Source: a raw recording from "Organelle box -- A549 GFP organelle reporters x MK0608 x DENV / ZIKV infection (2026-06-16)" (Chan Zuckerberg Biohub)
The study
Live A549 human lung adenocarcinoma cells carry one GFP organelle marker and one mCherry virus reporter. They are left uninfected or infected with dengue or Zika virus, with MK-0608 (an inhibitor of viral genome replication) or its solvent DMSO.

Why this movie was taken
It is one field of many in a systematic collection, not chosen for what it shows. Here (well C3) cells received dengue virus and DMSO. Top left: GFP-G3BP1, a stress granule marker (maximum projection, which may not span the cells' depth). Top right: label-free phase, one plane. Bottom left: mCherry pAL40, a DENV infection sensor; from general knowledge, such sensors are anchored in the endoplasmic reticulum and enter the nucleus once cut by viral protease. Bottom right: merge, GFP green, mCherry magenta. Four frames at 0, 6, 12 and 18 h after the first; filming began a few hours after virus was added, dose not given. 0.353 µm per pixel. Fixed contrast, gamma 0.7; bright parts can saturate. Bleaching, drift and focus are uncorrected. Cells can move, divide or detach unseen between frames.

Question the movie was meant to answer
How do the G3BP1 marker, the sensor and the cells look over 18 h in the dengue-infected, vehicle-treated well, compared with uninfected and MK-0608-treated wells?

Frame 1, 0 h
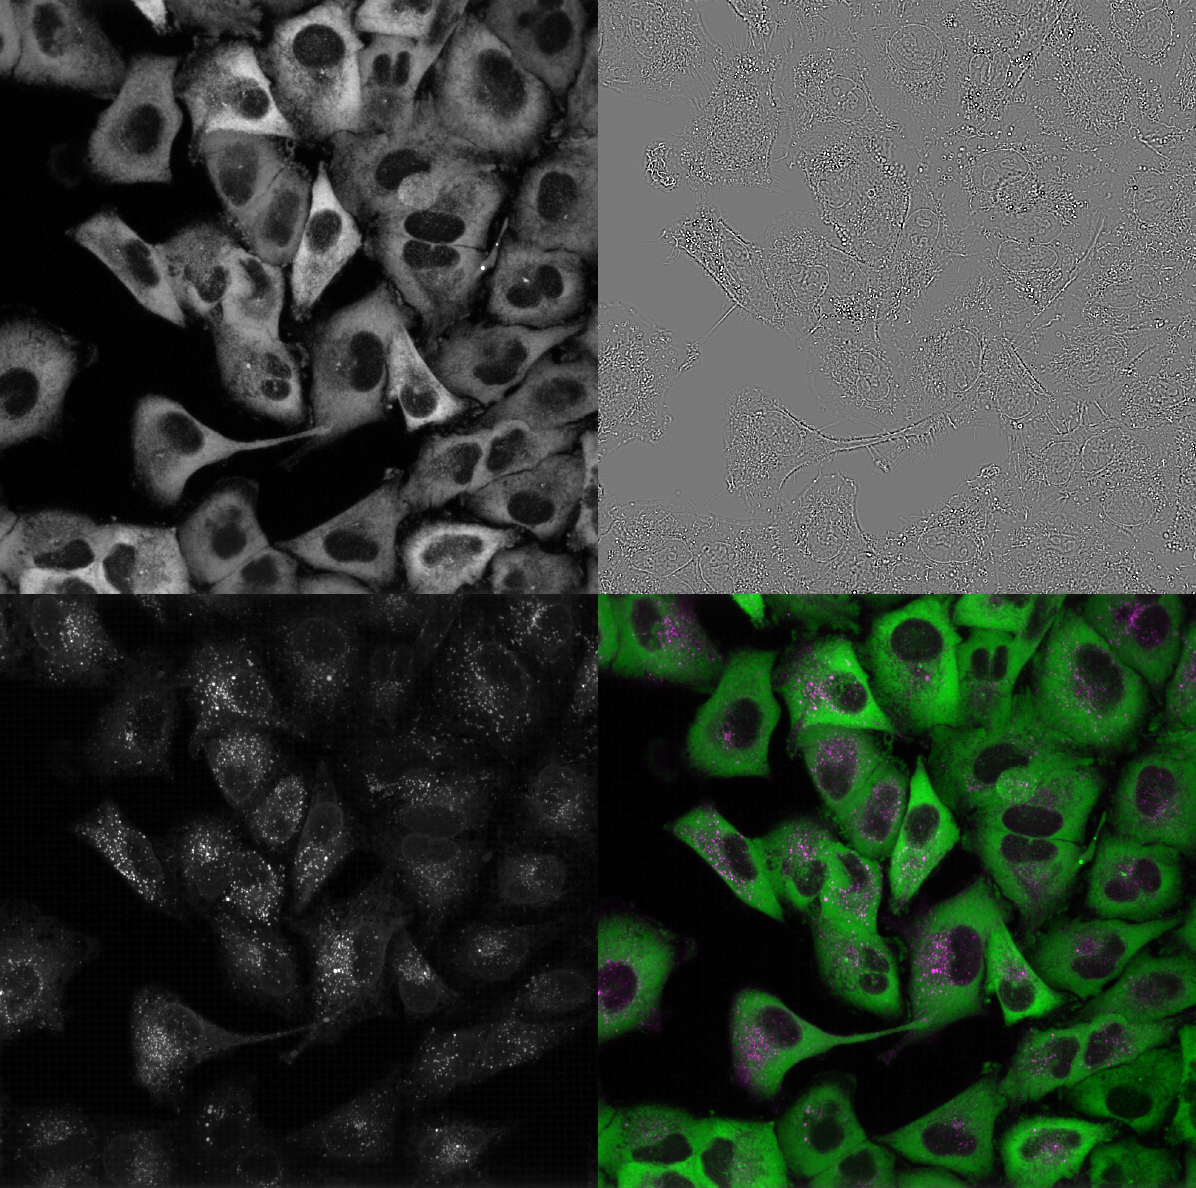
These A549 lung epithelial cells are a few hours into exposure to dengue virus, a positive-strand RNA virus that is translated and replicated on the endoplasmic reticulum (ER). G3BP1 is an RNA-binding protein that normally stays dispersed in the cytosol. When translation initiation stalls, it condenses with untranslated mRNA into stress granules; in other work dengue-infected cells lack them and resist arsenite, a drug that normally induces them (reviewed in PMC6613768). The sensor reports viral protease, which should free its mCherry from the ER so that it collects in the nucleus. With only the DMSO vehicle present, viral replication is not blocked by drug.

At this point the sensor looks uncut. Its mCherry forms a faint cytoplasmic haze and outlines many nuclei as a thin rim, as expected of a protein held in the ER and the nuclear envelope continuous with it, and no nucleus is strongly filled. Uninfected cells show the same rims, haze and bright puncta, so the puncta are not viral structures; they are probably lysosomes holding degradation-resistant mCherry. The cells also look largely unstressed: G3BP1 fills the cytoplasm smoothly and is mostly excluded from nuclei, its level varying from cell to cell, and the few small bright specks do not amount to a stress granule response. The cells are spread and attached, and one at the edge of a gap extends a long process toward its neighbours. Infection cannot be confirmed or excluded in any cell here.

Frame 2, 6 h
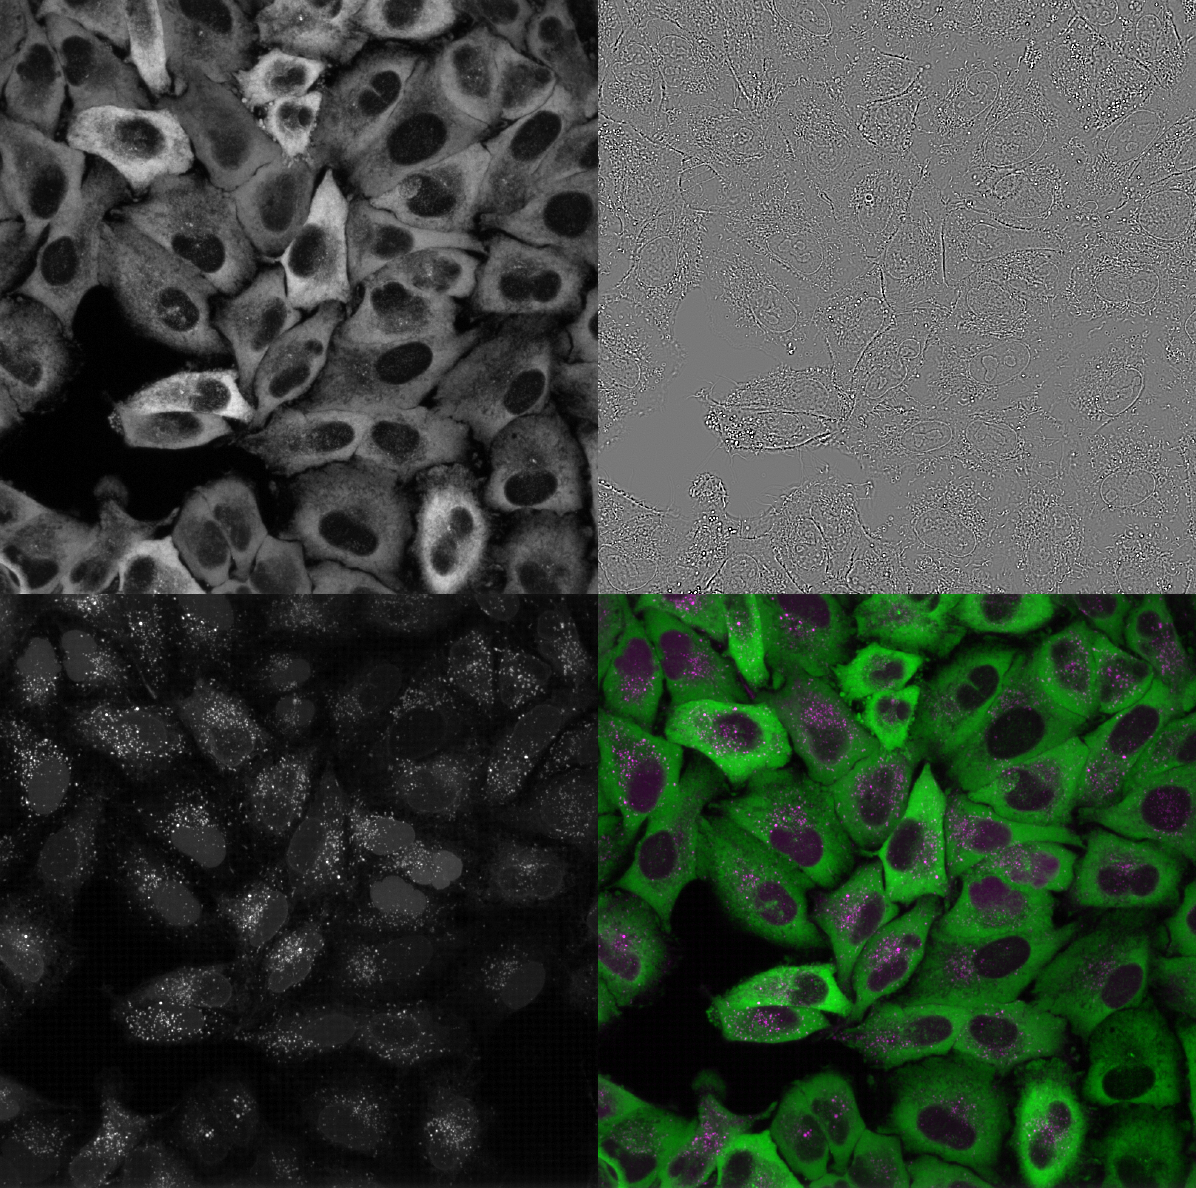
Viral protease has probably begun to act in a subset of cells. The sensor's mCherry now fills several nuclei evenly, most clearly in a cluster near the middle of the field and in cells by the upper gap edge, whereas at 0 h no nucleus was strongly filled. Such filling fits dengue's NS2B-NS3 protease cutting the sensor at the ER, which would mean that viral genomes have been translated; a similar ER-anchored reporter in other cells began moving to the nucleus about 8 h after infection (PMC9640912). About nine nuclei are clearly filled, against two at most in uninfected or MK-0608-treated fields at this time, so cleavage without virus is an unlikely cause. The nuclear signal is still modest and neighbouring nuclei remain dark, many with an uncut rim, so infection is probably unsynchronised, though unequal sensor expression could contribute. The puncta persist in both kinds of cell, as in uninfected cells, so they are unrelated to infection.

G3BP1 stays smooth in the cytosol, even around filled nuclei, so stress granules have not assembled; this alone cannot show that dengue is suppressing them. The cells are more crowded and the gap has shrunk, through migration and probably division, given small paired cells, so few can be matched to 0 h.

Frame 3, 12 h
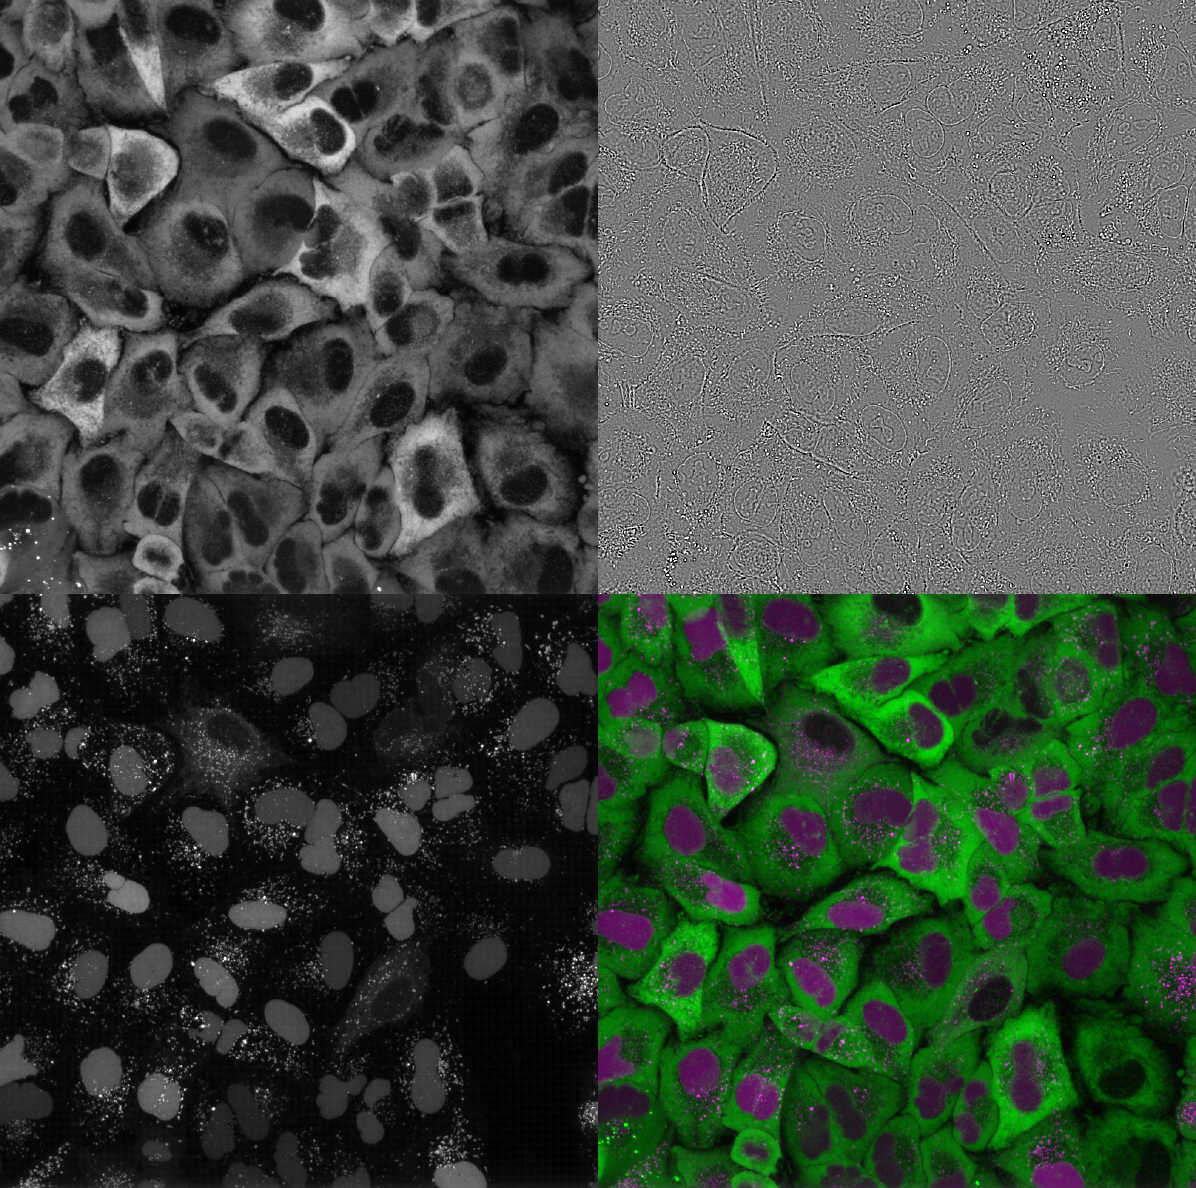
Viral protease activity now appears to have spread to most of the layer. The sensor's mCherry fills the great majority of nuclei, about 1.6 times as strongly as in the few filled at 6 h, and most of these cells have little cytoplasmic haze left, as expected if the ER-bound pool has been cut. Uninfected wells show almost no filled nuclei at this time, so the cleavage depends on virus; in MK-0608-treated infected fields fewer nuclei are filled, and more dimly, so genome replication probably speeds it. Two cells, one above the centre and a spindle-shaped one below it, keep a clear ER-like signal around dark nuclei, and a few fainter ones near the upper edge, some with lobed nuclei, keep their nuclear rims, so all are probably uninfected or lagging. Cells with little sensor signal at all are uninformative. Dengue's cycle usually takes about a day, so this is probably delayed first-round infection rather than spread from neighbours.

G3BP1 remains diffuse around filled nuclei, so extensive protease activity has not brought a general stress granule response. The exception is a flat corner cell whose nucleus is filled and whose cytoplasm holds a scatter of compact G3BP1 foci. They lie inside the cell, so debris is unlikely; stress granules and protein aggregates both remain possible. The cells have largely closed the gap and stay spread, with no obvious widespread death.

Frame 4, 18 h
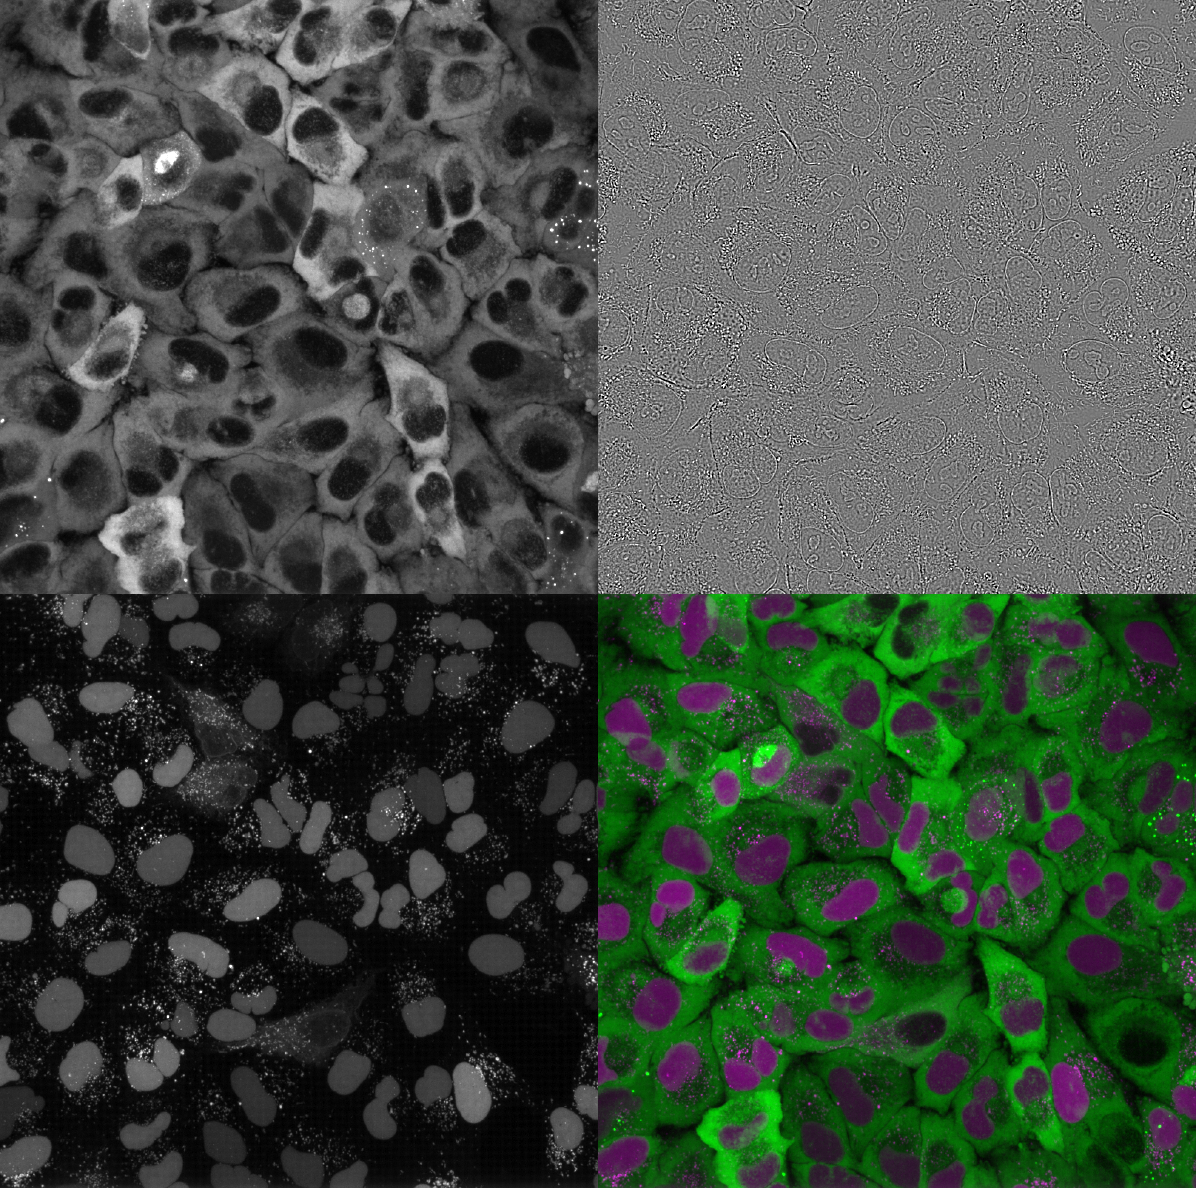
Sensor cleavage has nearly reached its ceiling in number of cells, while cut mCherry keeps building up inside them. Most nuclei remain filled, little changed in number from 12 h but about 30% brighter in the median cell, so protease is probably still working on newly made sensor. Uncut sensor persists around dark nuclei in a spindle-shaped cell, in two adjacent cells where one stood before, possibly its daughters, and more faintly in a few near the upper edge. These cells may be uninfected or poorly permissive.

G3BP1 stays diffuse in most cells, but about five, whose nuclei are filled where visible, now contain scattered bright cytoplasmic foci, against one at 12 h; the corner cell probably still carries its own. The foci do not match the sensor puncta, so they are not simply the same vesicles. They recur in another field of this well and are absent from uninfected wells, which ties them to infection, though they could be stress granules or aggregates of overexpressed protein. Two cells hold dense G3BP1 in a nuclear indentation, too large and irregular for typical granules; one of them also has small foci, which favours aggregation. Many nuclei are indented or lobed, but lobed nuclei are also common in uninfected cells, so a viral push on the nucleus is uncertain. A blebbing cell at one edge is probably dying, while the layer remains attached.

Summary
Dengue virus translates its genome on the ER, where its protease should cut the sensor and free mCherry to enter the nucleus. G3BP1 condenses into stress granules when translation initiation stalls. At 0 h, A549 cells held diffuse cytosolic G3BP1, and their sensor looked uncut: puncta, a faint haze and thin nuclear rims, with no strongly filled nuclei. By 6 h a subset had modestly filled nuclei beside dark neighbours, consistent with protease activity starting unevenly. By 12 h most nuclei were filled and cytoplasmic haze had largely gone. At 18 h the number of filled nuclei had nearly levelled off, but they were about 30% brighter, leaving a few cells with uncut sensor around dark nuclei. This timing probably reflects staggered first-round infection, though spread is not excluded. G3BP1 stayed diffuse in most cells throughout. Bright foci appeared in one corner cell at 12 h and about five cells at 18 h. Meanwhile the cells nearly closed their gap by 12 h and remained attached, without widespread death, though one blebbing cell at 18 h was probably dying.

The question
The movie describes the dengue–DMSO well, and the sister wells supply the comparison. In two uninfected fields, one with DMSO and one with MK-0608, the sensor kept its puncta, haze and nuclear rims and almost no nucleus filled over 18 h, so filling depends on virus. In two infected, MK-0608-treated fields, filling was delayed rather than abolished: one or two clearly filled nuclei at 6 h (eight or nine in DMSO fields), 12 and 21 at 12 h (36 and 50), then 30 and 33 at 18 h (39 and 51), with more cells still uncut. The drug class blocks the viral polymerase (PMC4862633), so cleavage under drug could come from protease translated from incoming genomes, or from incomplete block; the movie cannot separate these. G3BP1 stays mostly diffuse in every condition. Cells with clustered foci are commonest in the infected DMSO well, rare in the infected drug fields and not seen in uninfected ones. Diffuse G3BP1 cannot show that dengue suppresses stress granules, since uninfected, unstressed cells look the same. Cells crowd and close gaps in all wells. Each condition is one or two fields, with one well per treatment, so the differences are not statistically tested.

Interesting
First, a few cells keep uncut sensor beside responding neighbours (12 and 18 h); two touching ones may be sisters. They may have escaped infection or be poorly permissive, or carry faulty sensor. Confidence is high in the pattern, low in the cause. Viral RNA or NS3 staining and lineage tracking would distinguish these.

Second, G3BP1 foci appear late in few cells, nearly always with filled nuclei, recur in another field of the well, and do not match the sensor puncta. They could be stress granules escaping viral suppression, or aggregates. Confidence is high that they are cellular, moderate that they follow infection, low that they are stress granules. Poly(A) RNA and eIF3 staining and cycloheximide would test this.

Third, dense G3BP1 fills nuclear indentations at 18 h here and in another field of this well, and was not seen in the uninfected fields checked. This suggests late, infection-linked aggregation. The nuclear shape is less telling: lobed nuclei are common in uninfected cells, and a rounded G3BP1-containing body against a nucleus already existed here at 0 and 6 h, so a line-specific trait or engulfed material is plausible. Confidence that virus bends the nuclei is low. 3D imaging with ER and lamin markers across wells would help.

